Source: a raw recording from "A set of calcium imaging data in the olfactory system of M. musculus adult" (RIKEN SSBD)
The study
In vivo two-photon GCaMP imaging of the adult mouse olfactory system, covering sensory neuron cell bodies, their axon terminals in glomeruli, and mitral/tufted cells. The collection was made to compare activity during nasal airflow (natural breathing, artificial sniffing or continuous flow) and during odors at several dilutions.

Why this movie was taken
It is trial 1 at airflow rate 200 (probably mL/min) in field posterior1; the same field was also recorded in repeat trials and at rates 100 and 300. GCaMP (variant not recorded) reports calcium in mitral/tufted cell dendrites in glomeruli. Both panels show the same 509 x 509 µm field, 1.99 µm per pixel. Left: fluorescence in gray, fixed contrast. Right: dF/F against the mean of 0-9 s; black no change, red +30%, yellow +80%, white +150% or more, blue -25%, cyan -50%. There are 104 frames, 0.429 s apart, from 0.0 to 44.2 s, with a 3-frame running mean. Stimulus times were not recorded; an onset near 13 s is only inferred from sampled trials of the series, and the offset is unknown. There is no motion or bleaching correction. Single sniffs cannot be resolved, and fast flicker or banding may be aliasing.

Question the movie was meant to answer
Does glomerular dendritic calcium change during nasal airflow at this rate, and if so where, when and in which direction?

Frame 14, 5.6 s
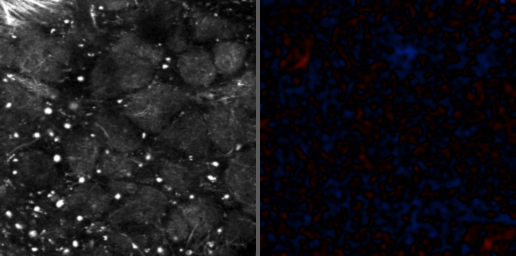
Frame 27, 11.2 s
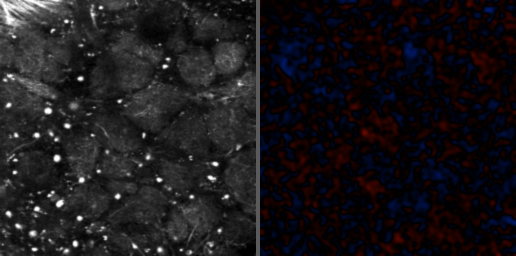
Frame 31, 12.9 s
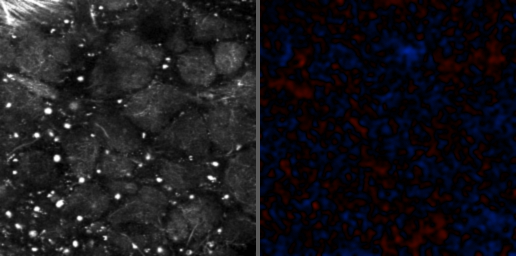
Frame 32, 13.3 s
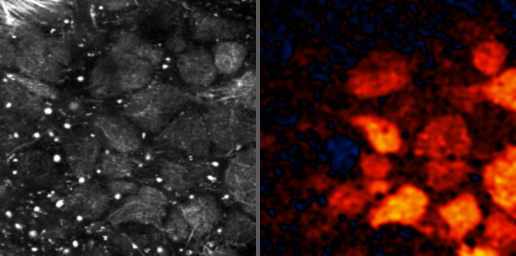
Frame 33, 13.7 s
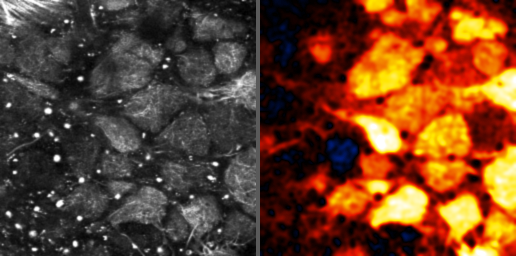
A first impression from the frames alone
Glomeruli that fluctuate alone before airflow seem to be those with prolonged or independent activity after it. Seen: comparing positions across the sheets, the unit below the central-right glomerulus is lowered at 0.9 s, raised at 2.1, lowered at 6.0, raised at 7.3 and lowered at 9.9 s. It later holds calcium at 24-26 s and rebounds near 32.6 and 42.9 s. The elongated glomerulus and small tuft are weakly raised near 11.2 s and later have long tails; the left glomerulus is raised near 12.4 s and later overshoots and wavers. My earlier notes did not link these early and late events. Inference: some glomeruli may have strong intrinsic bursting (external tufted cells) that airflow overrides and that reappears when drive ends. Known: external tufted cells can burst intrinsically. Caveat: early changes are weak, the match was made by eye, and the upper-right right member also rises early (8.6 s) without a long tail.

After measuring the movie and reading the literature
Restless glomeruli are not those with long tails
In one patch of mouse olfactory bulb, a few glomeruli fluctuate on their own before and after airflow, but of the five areas whose airflow response lingered longest only one was also among the nine most restless beforehand.

The tests that would decide cause (respiration log, no-flow trials, nerve block, cell-type label) are not possible with these files. What follows concerns pattern only, in one field and six trials.

Before airflow the unit below the central-right glomerulus flickers by about 5-7%, high and low at the times the first reader gave. Its two halves rise and fall together in 6 of 6 movies (r 0.70-0.95), and those of the left glomerulus do so too (0.57-0.94), while 60 tiles outside the ROIs reach at most 0.54. Lateral drift and saturation are too small to explain this. So at least these two glomeruli carry their own ongoing signal, before and after flow. It is not fully isolated: the surround of BelowCR follows it in part, more so after flow.

The link to prolonged activity fails. The elongated glomerulus and tuft, named as early flickerers, have ordinary baseline fluctuation; their early rises are within 1.7 SD. What marks them is a smooth, repeatable slow decay. Of five ROIs with tails above 20%, one is among the nine most restless; the correlation with tail is -0.02 in the mean and significant in 0 of 6 movies. Total residual activity is weakly positive in 6 of 6 movies, so a small link is not excluded; the main movie alone reaches p=0.026 with the cruder measure.

Baseline fluctuation does predict late fluctuation (0.75; p<0.05 in 5 of 6 movies), also across different trials (0.65, 0.71). Since tiles outside the ROIs show 0.71, noise and tissue properties can make much of that, and I do not claim it as a glomerular rule.

BelowCR stands out: first of 27 in late fluctuation in 6 of 6 movies. Its increase over baseline is above the median in 6 of 6 but largest in only 4, and in 2 after correction for its raised level. Boosted ongoing activity, weak lasting sensory drive and aliased breathing all remain open.

External tufted bursting is untested: theta bursts are not resolved here. Ongoing bulb activity that survives nerve block (PMC3166066) and ET bursting with long mitral depolarisations (PMC5776129) are known. The likely source paper could not be opened.

Next: image at 15-30 Hz with respiration, interleave no-flow trials, block the naris, and pool glomeruli over several animals. If BelowCR-like units fluctuate with the naris blocked, the source is internal; if not, sensory.

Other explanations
1. External tufted bursting overridden by flow and returning (first reader). For: Left's variability during flow is below pre-flow in 5 of 6 movies; BelowCR and Left fluctuate again after it. Against: no link to prolonged activity (0 of 6 for tail); ET theta bursts cannot be resolved at 2.3 Hz with a 3-frame mean; M/T dendrites are not separated by cell type; Left's fluorescence falls during flow, so inhibition fits equally. About 0.12 as a whole; ET contribution untested.
2. Breathing aliasing. For: the 0.16-0.31 Hz peak is shared by quiet ROIs R and CR, although filter and detrending alone could make it; no respiration trace. Different gains and phases would mimic independence. About 0.2 as main source; not excluded.
3. Noise, neuropil or dim tissue. Explains BR and much of the generic pre-late correlation (tiles 0.71; pre vs F0 -0.54). Does not explain half-half r of 0.7-0.95 in BelowCR against a tile maximum of 0.54.
4. Axial motion: about 0.05; not measurable here.
5. Processing: see tried_and_rejected; the running mean and dF/F shape the time scale and size but cannot create coherence confined largely to one unit.

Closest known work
NEAREST: PMC3166066 (passages opened): spontaneous activity of rat bulb output-layer units survives lidocaine block of the olfactory nerve, so is largely inherent or centrifugal; 67% of units with recorded respiration were synchronised to it. Same: ongoing bulb activity. Differs: single units, no glomerular imaging, no relation to post-stimulus activity. It cites Hayar 2004 for ET theta bursting.
PMC5776129 (passages opened): ET rhythmic bursting and spontaneous or nerve-evoked long-lasting mitral depolarisation in slices. Same: a glomerular circuit with both. Differs: slice, no comparison across glomeruli.
PMC6597857 (passages opened): in vivo GCaMP6f in mitral and tufted cells; baseline 'could fluctuate over the course of a trial'. Differs: cells and single inhalations.
PMC12506969 (passages opened): airflow discrimination. PMC11908152 (passages opened): heterogeneous odour responses of M/T glomeruli. Neither passage tests this. PMC4219419 (opened): no matching passage. PMC6596515: not available.
LEFT AS NEW, in what was opened: the per-glomerulus comparison of pre-flow fluctuation with tail (a negative) and the single unit BelowCR.

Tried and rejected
Raw SD replaced by split-half covariance because of shot noise in dim ROIs; display smoothing leaks between checkerboard halves, so separated halves were also used. Trial-locked fluctuation: rejected, r near 0. Explanation by F0, area or evoked size: partials unchanged. Dependence of the pre-late relation on BelowCR, Left and BR: rejected (0.69 without them). Glomerular specificity of that relation: rejected by tiles. My earlier wording that BelowCR's increase is the largest in all movies and its signal stops at its edge: withdrawn. 'Airflow overrides' in general: untestable, since variability during flow in other ROIs is dominated by the evoked waveform.
PROCESSING: the 3-frame mean removes fast events and, with detrending, shapes the 3-6 s period; dF/F enlarges noise in dim ROIs; one optical plane, no projection. Averaging six movies was checked per movie. All p values uncorrected; ROIs share a field and are not independent.

